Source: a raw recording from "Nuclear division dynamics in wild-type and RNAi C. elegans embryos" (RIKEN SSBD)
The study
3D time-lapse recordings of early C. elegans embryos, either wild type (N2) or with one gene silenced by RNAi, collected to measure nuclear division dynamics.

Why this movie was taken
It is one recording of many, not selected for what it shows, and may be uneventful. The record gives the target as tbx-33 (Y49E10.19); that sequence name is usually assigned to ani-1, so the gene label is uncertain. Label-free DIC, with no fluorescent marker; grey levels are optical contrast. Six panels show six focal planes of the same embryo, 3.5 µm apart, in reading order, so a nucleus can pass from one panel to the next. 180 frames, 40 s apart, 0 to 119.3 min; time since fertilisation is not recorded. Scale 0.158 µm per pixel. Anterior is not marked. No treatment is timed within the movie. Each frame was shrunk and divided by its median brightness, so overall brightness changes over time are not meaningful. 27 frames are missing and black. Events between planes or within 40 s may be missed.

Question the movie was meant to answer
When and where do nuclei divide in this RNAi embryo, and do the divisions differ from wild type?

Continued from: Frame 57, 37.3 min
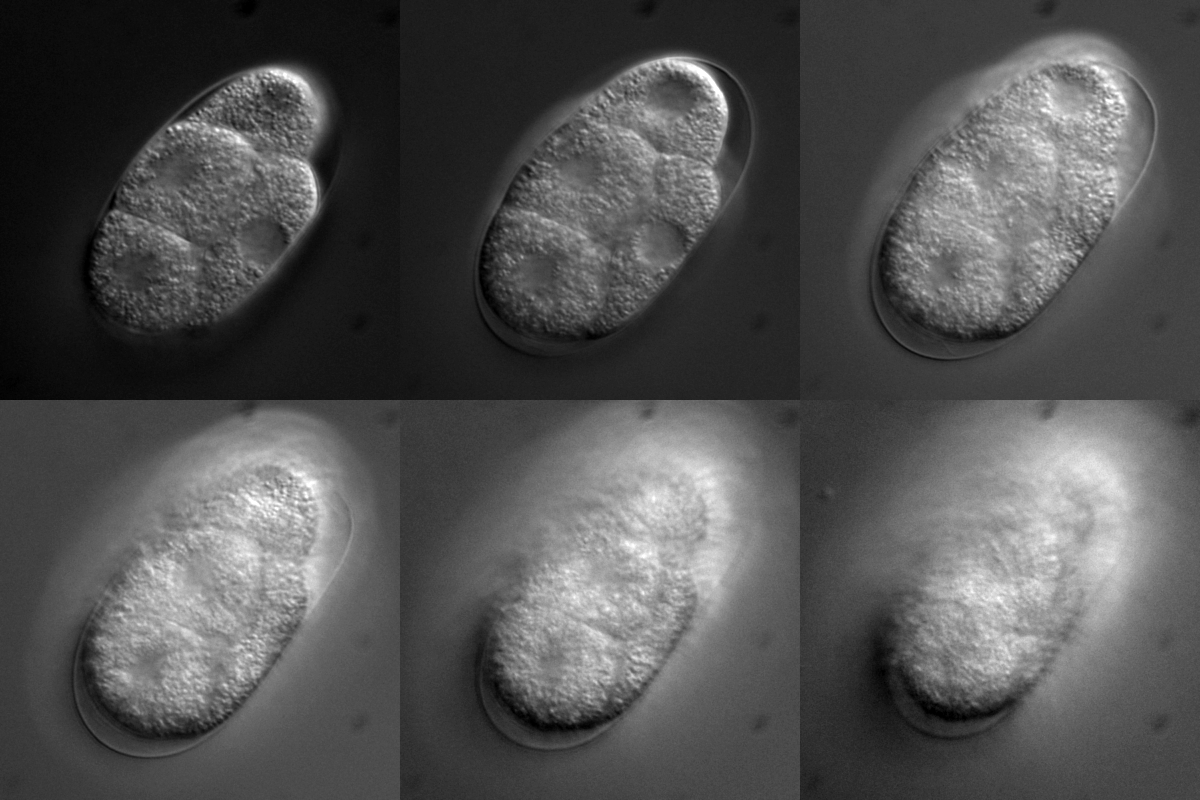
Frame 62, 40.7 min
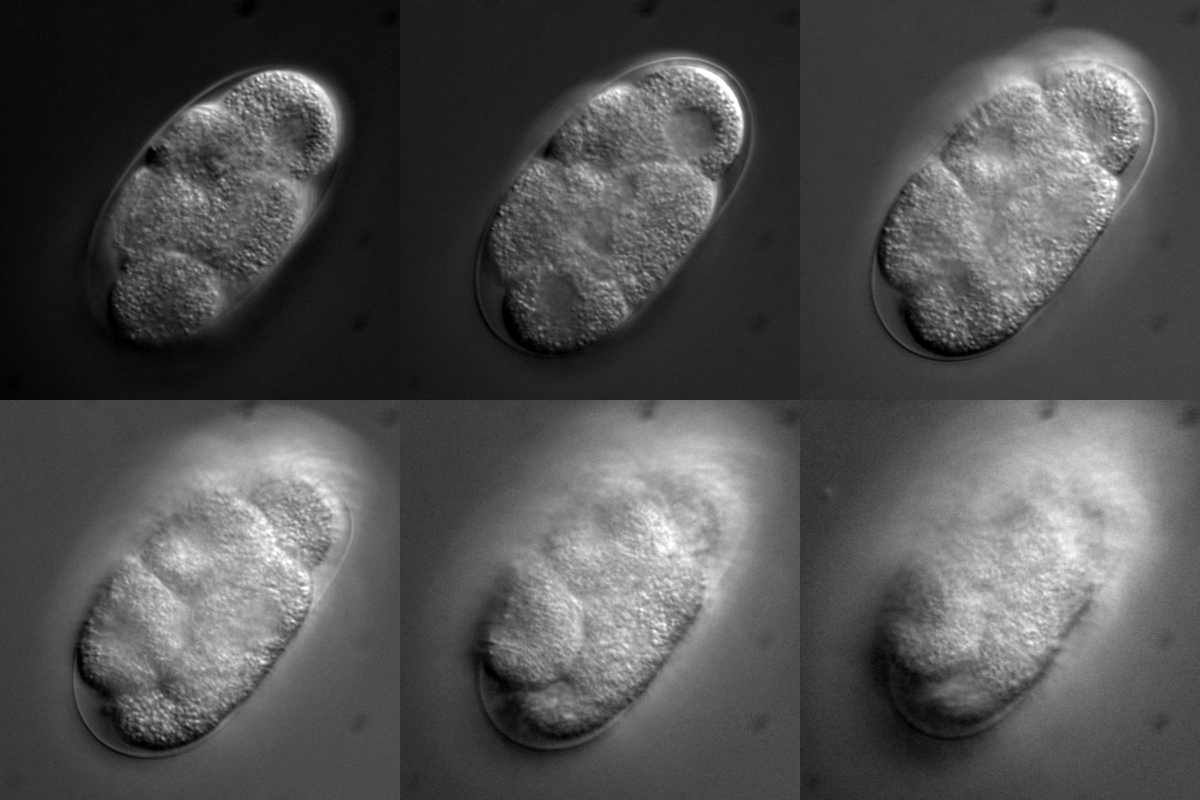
ABa has divided, ABp is probably dividing, and EMS has entered mitosis after them, so the wild-type order still holds. From 38.7 min a notch cuts into ABa's anterior free surface, and by 40.7 min it is deep. One daughter lies at the anterior tip in shallower planes; its sister is deeper and displaced dorsally and posteriorly. This supports the stacked spindle inferred earlier. If the first plane is nearest the viewer, these are ABal and ABar, skewed as in wild type, where chiral actomyosin flow tilts the spindle. ABp has narrowed and shifted posteriorly, but its daughters cannot be clearly separated.

EMS's nucleus, sharp at 38.0 min, softens at 38.7–39.3 min and is lost by 40.7 min, suggesting envelope breakdown 2–4 min after the AB daughters'. It had also dropped about one or two planes within 40 s; a roll of the embryo as the AB spindles elongated could explain this. P2 keeps a large, sharp nucleus and has refilled the posterior shell.

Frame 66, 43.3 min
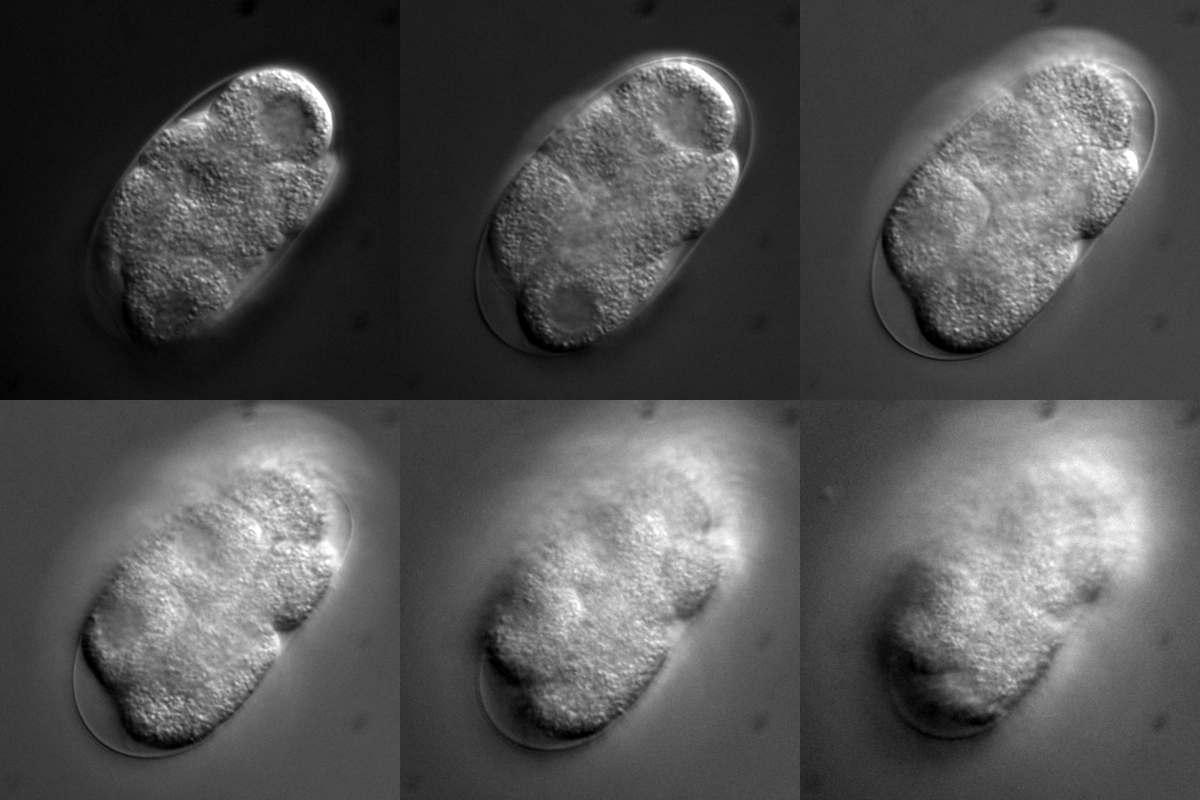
EMS has now begun cleaving, after the AB daughters and before P2, so the wild-type order holds. Its ventral flank is smooth until about 42.0 min, notched by 42.7 min and deeply cut 40 s later in several planes, probably by actomyosin constriction. The furrow crosses EMS's long axis, implying a roughly anterior–posterior spindle. In wild type, Wnt and MES-1/Src signalling at the P2 contact orients this spindle, and the daughters are MS anteriorly and E posteriorly [PMC11030239]. The inner side of the furrow is unresolved, so complete separation and relative daughter size remain uncertain.

ABa's deep daughter, probably ABar, has risen about two planes (roughly 7 µm) since 40.7 min, and its rounded outline and sharp inner boundary now stand out along the dorsal flank in the third plane. ABal, at the anterior tip, has pulled away from the shell and holds a distinct nucleus, consistent with interphase import. ABp's daughters are still hard to separate, although smooth patches at two depths are probably their re-forming nuclei.

P2 stays at the posterior pole with a large, sharply bounded nucleus, so its envelope remains intact about 3 min after EMS lost its own.

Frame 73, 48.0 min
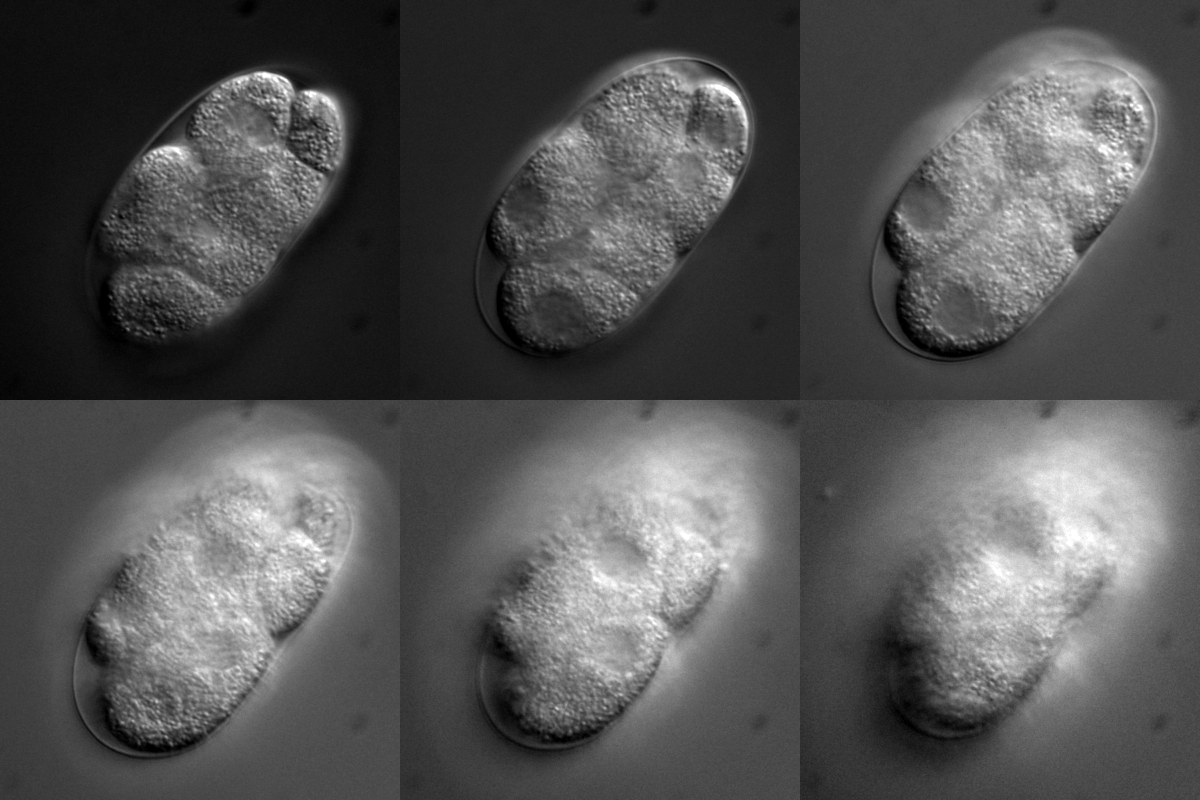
P2 has divided, giving an eight-cell embryo in the wild-type order: AB daughters, EMS, then P2. P2's nucleus is sharply bounded to about 44.0 min, ragged at 44.7 and replaced at 45.3 by a granule-poor zone that lengthens toward the posterior pole by 46.0 min, consistent with envelope breakdown and spindle elongation. A notch is visible in its outer surface at 46.0 min and is deep by 46.7, about 3–4 min after EMS's. By 48.0 min a boundary separates two cells, each with its own nucleus. The smaller, densely granular cell at the pole is probably P3, and the larger dorsal cell C, so P-lineage polarity still appears to displace the cut.

E and MS have re-formed nuclei on the posterior and anterior sides of the ventral furrow, which persists, so EMS cytokinesis has probably held.

The anterior cells also shifted in depth. ABar's nucleus on the dorsal flank rose one to two planes, while ABal's and MS's sank by about one. This suggests rolling about the long axis, perhaps from packing after division or chiral cortical flow. E's nucleus did not sink, so the embryo did not turn as one rigid body.

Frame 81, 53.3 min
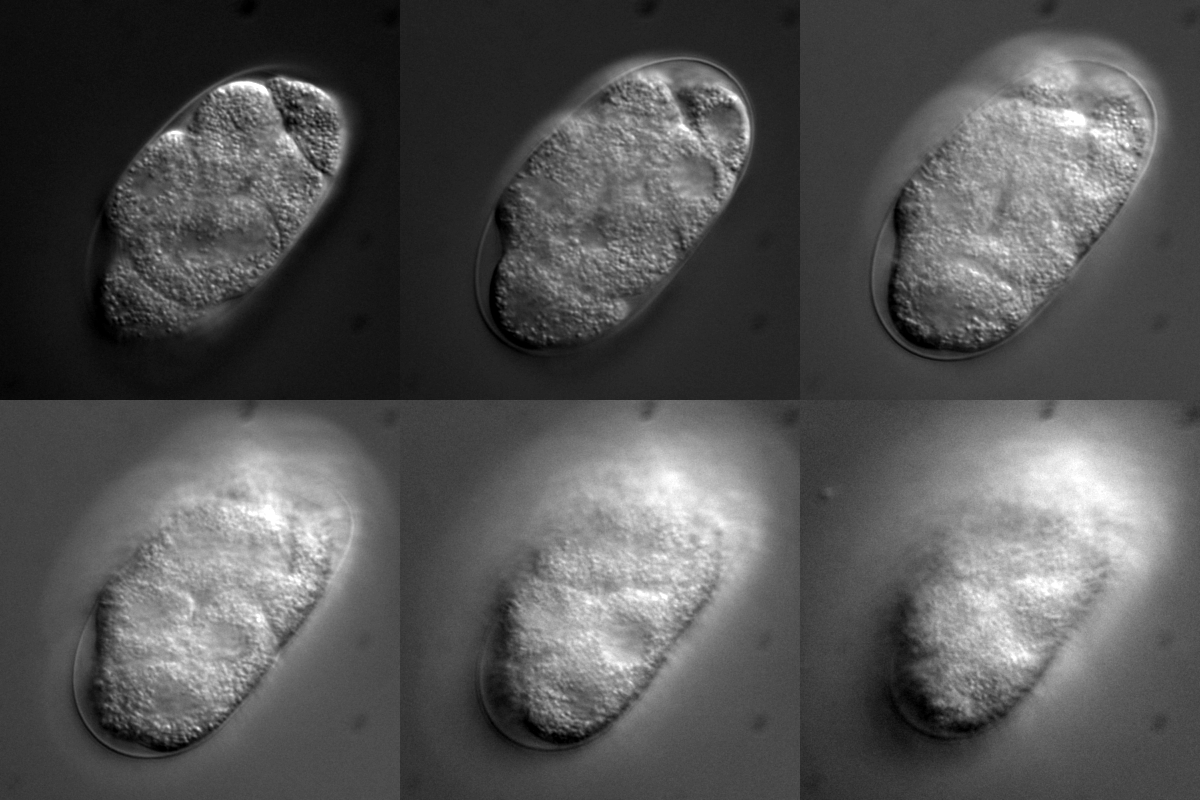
The four AB granddaughters are entering mitosis nearly together, after P2 has divided, as in wild type. ABar's nucleus on the dorsal flank is clear at 50.0 min and fades by about 52.0. ABal's, at the anterior tip, is sharp at 50.0 min, recognisable at 51.3 and gone by 53.3. ABpr's large deep nuclear area is also lost by about 53.3 min, consistent with envelope breakdown. In the shallowest plane, ABpl's smooth area has stretched into an elongated granule-poor zone near mid-embryo, probably its spindle. These breakdowns come about 16 min after those of ABa and ABp. Their synchrony fits the shared cell-cycle clock of AB descendants.

The EMS and P2 daughters lag behind. E, on the posterior-ventral side, and P3, at the posterior pole, keep round, sharply bounded nuclei in the second plane, and MS keeps its nucleus deeper. C's nucleus is clear at 48.7 min and disappears by 51.3, but its cell neither elongates nor furrows. A shift out of focus is therefore more likely than mitosis only about 5 min after C was born. Mitosis is thus confined to one lineage rather than embryo-wide.

The flank clefts have become shallower as the cells press together.

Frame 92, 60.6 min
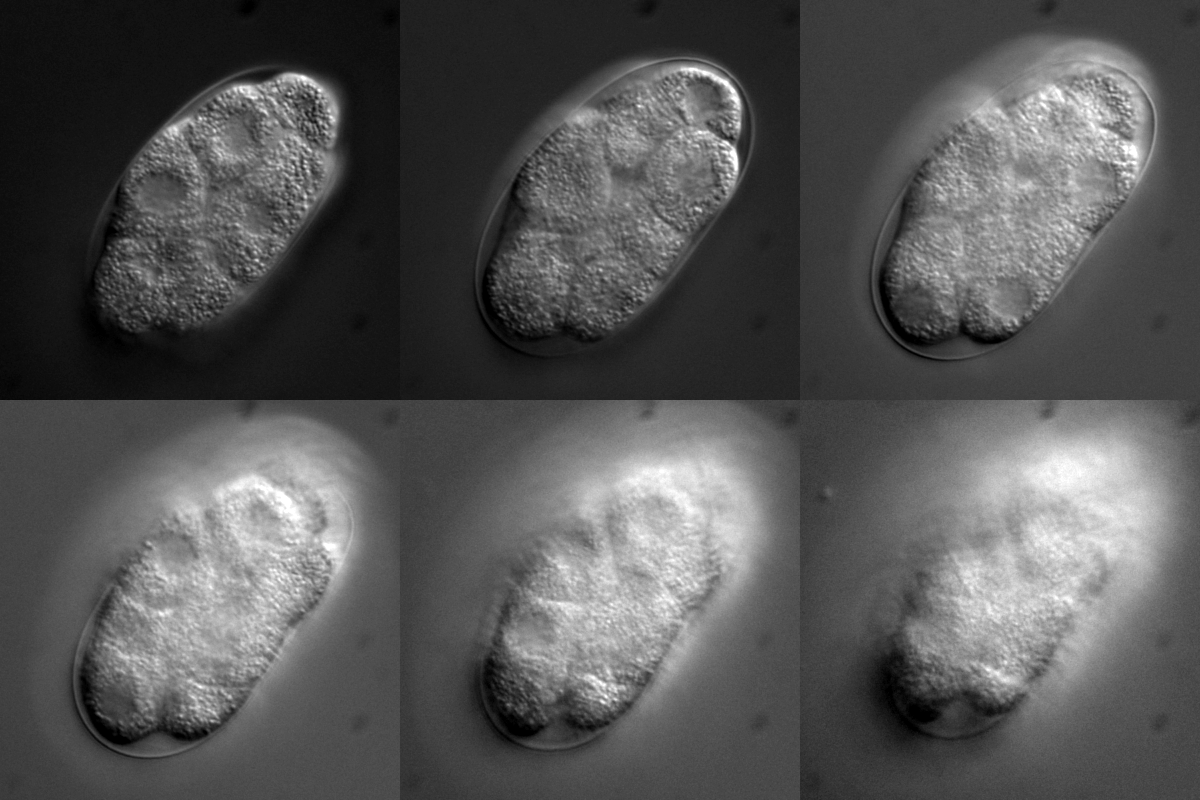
The AB granddaughters have divided, bringing the embryo to about the 12-cell stage, and MS and E are now following. At the anterior tip a cleft cuts in through the deep planes at 54.7 min. By 57.3 min two smooth nuclei lie there, and by 59.3 min a boundary divides their cells. These are AB descendants, although whether they are sisters is uncertain, and the cleft between them keeps deepening.

In the shallowest plane, ABpl's elongated zone is replaced by two nuclei separated by a boundary by about 57 min, supporting the earlier spindle reading. Deep on the dorsal side, ABpr's region shows two rounded bulges at 54.7 min and a nucleus in each by 57.3. All four AB divisions are therefore probably complete within a few minutes of one another.

MS's large deep nucleus stays clear through 57.3 min and fades by about 59 min. E's nucleus softens slightly later; by 60.6 min E has rounded up beside P3 with only a diffuse smooth area, so both cells are probably entering mitosis, MS slightly first. This is about 16–17 min after EMS cleaved. P3 and C, the P2 daughters, keep distinct nuclei and remain in interphase, the more posterior lineages again running more slowly.

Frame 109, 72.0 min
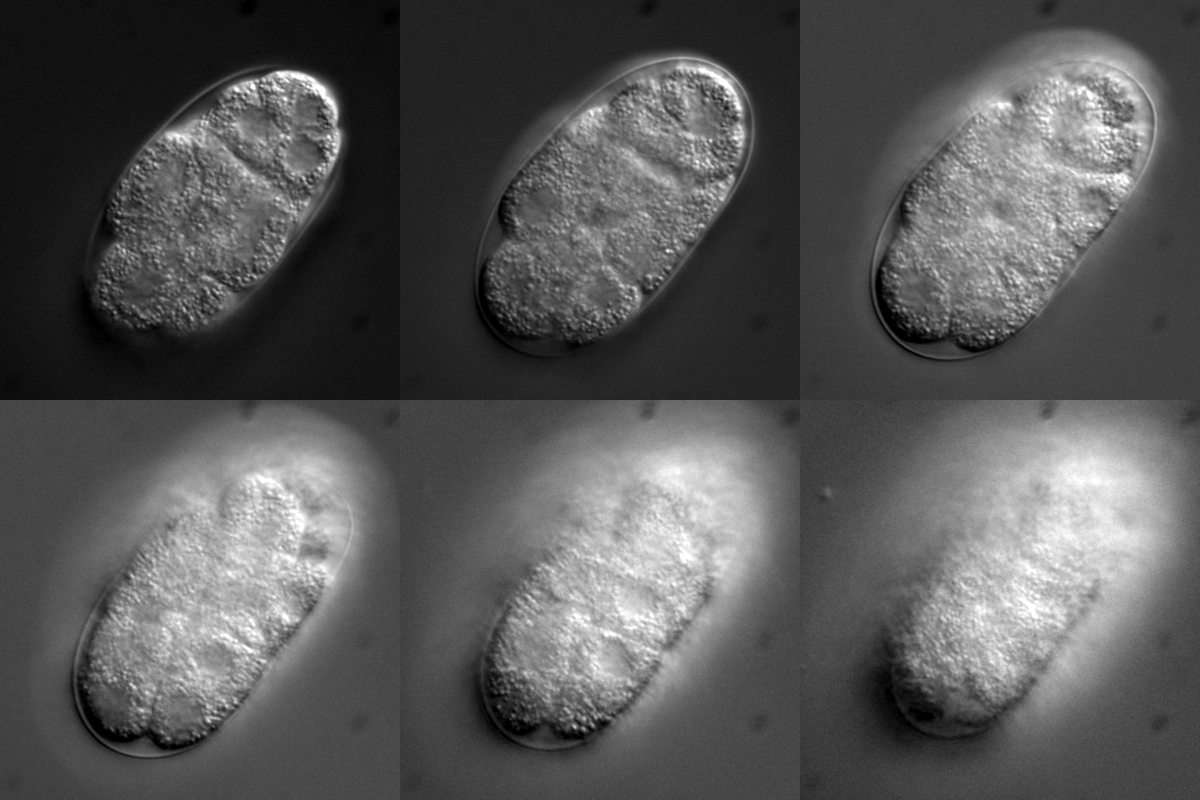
The embryo has passed through a staggered series of divisions in the wild-type order: MS, then E, then C, and now the eight AB cells. MS was cleaving by 62.6 min, when a ventral notch opened in the deep planes. E, rounded beside P3 at 61.3 min, showed new boundaries by 64.0. By 66.6 min one small nucleus, probably Ep's, lies beside P3 in the first plane and another, probably Ea's, sits about two planes deeper on the anterior side.

C followed. Its nucleus swelled until about 66 min, blurred at 66.6 and was lost by 68.0 as the cell stretched. By 70.7 min a boundary separates one C daughter, with its own nucleus, from P3; the sister is less clear. C thus divided before the AB cells, matching the wild-type 15-cell stage.

Nuclei in mid-embryo and anterior AB cells stay distinct at 70.7 min and fade by 72.0, about 20 min after the previous AB breakdown, so their cycle is lengthening. At the posterior end a C daughter, P3 and Ep form a close trio beyond a sharp transverse boundary. P3 keeps a distinct nucleus about 25 min after its birth, consistent with the slow germline cycle.

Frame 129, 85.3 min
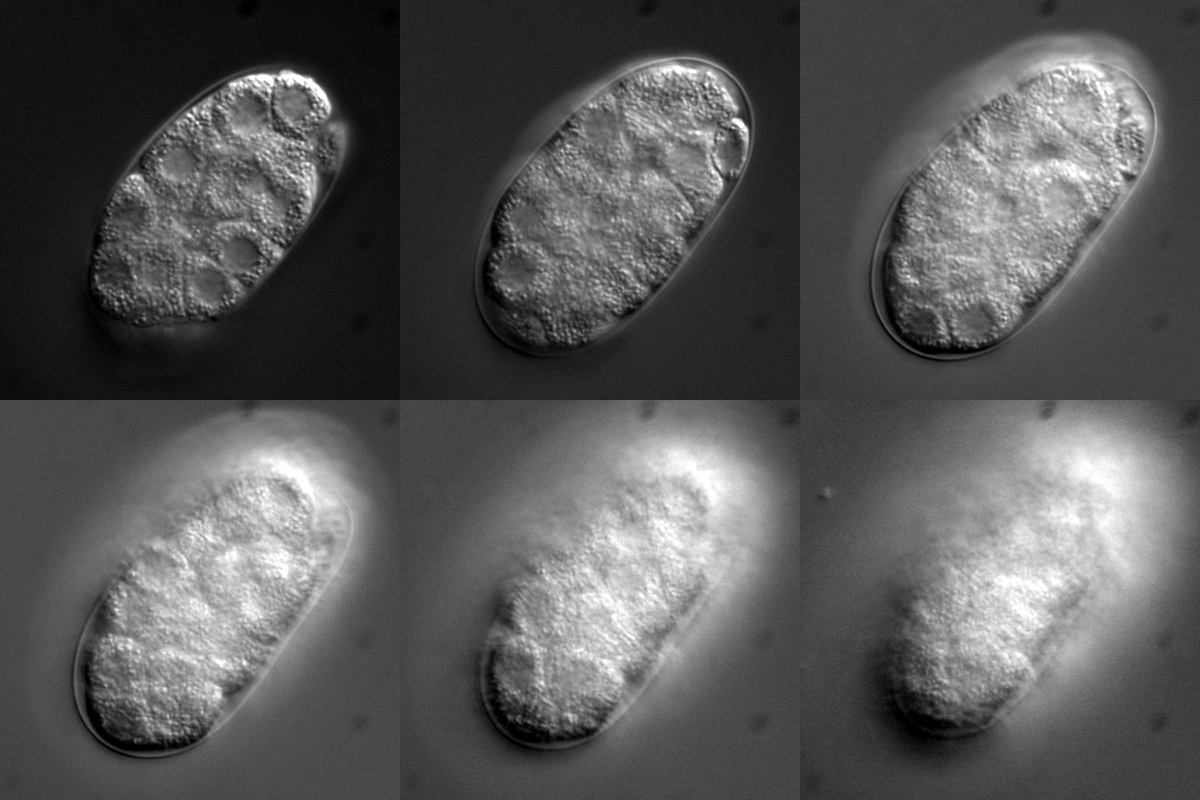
P3 has divided unequally to make the germline founder P4, and the AB cells have finished their round, bringing the embryo to about the 24-cell stage. In the second plane P3's nucleus loses its outline by 73.3 min and an elongated granule-poor zone spans the cell at 74.0. A furrow cuts in at 74.7 min, about 28 min after P2's. By 76.6 min a small oval cell, roughly 9 by 5 µm with its own smooth nucleus, lies against the posterior-ventral shell and persists to 85.3; this is probably P4. Its larger sister at the posterior pole, probably D, rounds up and holds a distinct nucleus beside a C daughter. The germline lineage thus still makes the smaller cell.

The AB cells that had lost their nuclei at 72.0 min are replaced from about 74–78.6 min by smaller cells with new boundaries and nuclei, as expected for cleavage without growth. There is no clear sign of failed cytokinesis.

Ep's large nucleus, in the first plane until about 79 min, lies in the second plane by 80.7, away from the surface and beneath P4. This may be the start of E-cell ingression, which in wild type begins at about this stage [PMC4152275], although tilt could contribute. A small gap beside it is probably nascent blastocoel or a wide cell junction.

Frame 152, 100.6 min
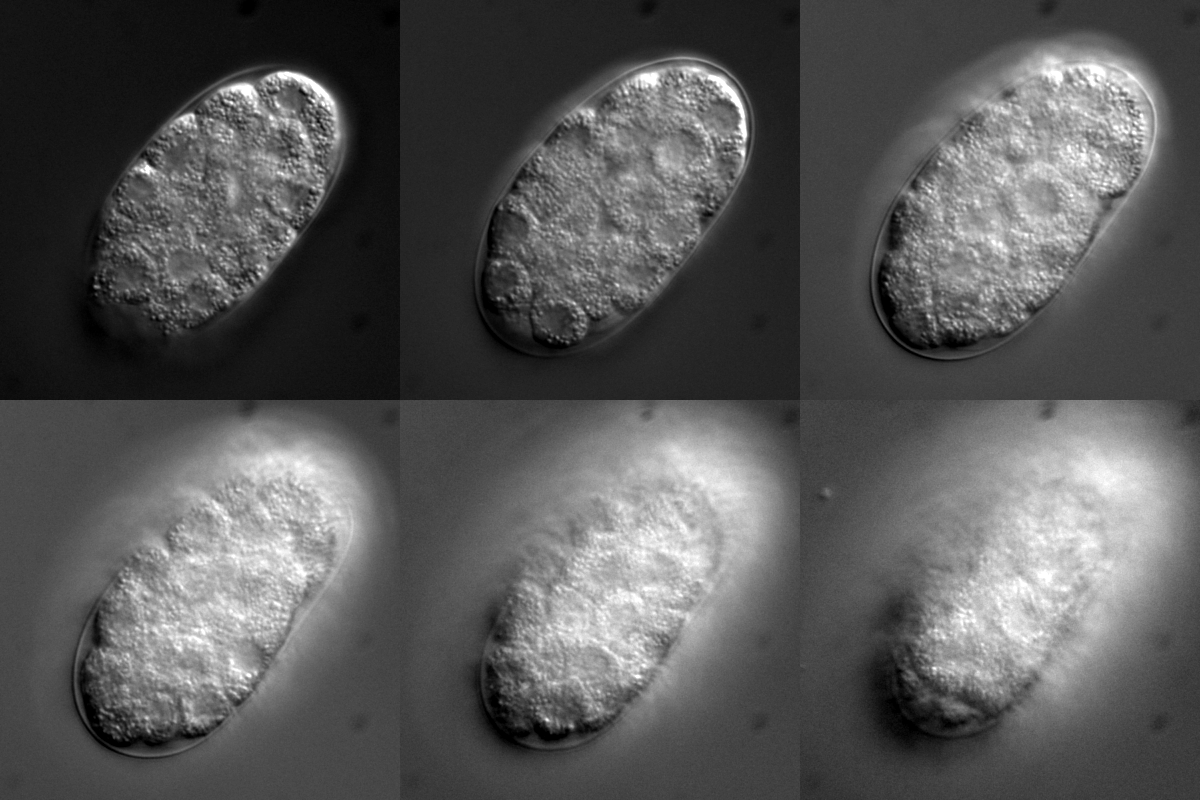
The embryo is passing through another staggered round, while the two E daughters stay in a long interphase in the posterior interior. A C daughter beside D went early. Its large nucleus in the shallowest plane is clear at 88.0 min and diffuse by 90.0, then forms an elongated zone at 92.0 as the surface notches, and two nuclei occupy the region by 94.0 min. That is about 22–25 min after C itself divided. D keeps its nucleus nearby.

The AB cells follow. At the anterior end an elongated granule-poor zone crosses a cell in the shallowest plane at 94.0–96.6 min. A large nucleus in the second plane sharpens until 95.3 min and disappears by 98.0. By 100.6 min small round cells with compact nuclei occupy this end. The AB cycle is now roughly 22–25 min, consistent with continued slowing.

Two large nuclei, probably those of Ea and Ep, remain sharp in the second and third planes. Ea's has moved inward from the ventral side, while P4 and neighbouring cells spread over the surface and into the shell gap. This fits ingression of the endoderm precursors, whose extended cycle in wild type sets them apart from MS daughters [PMC4152275]; apical constriction cannot be seen directly. Cytokinesis shows no clear failure.

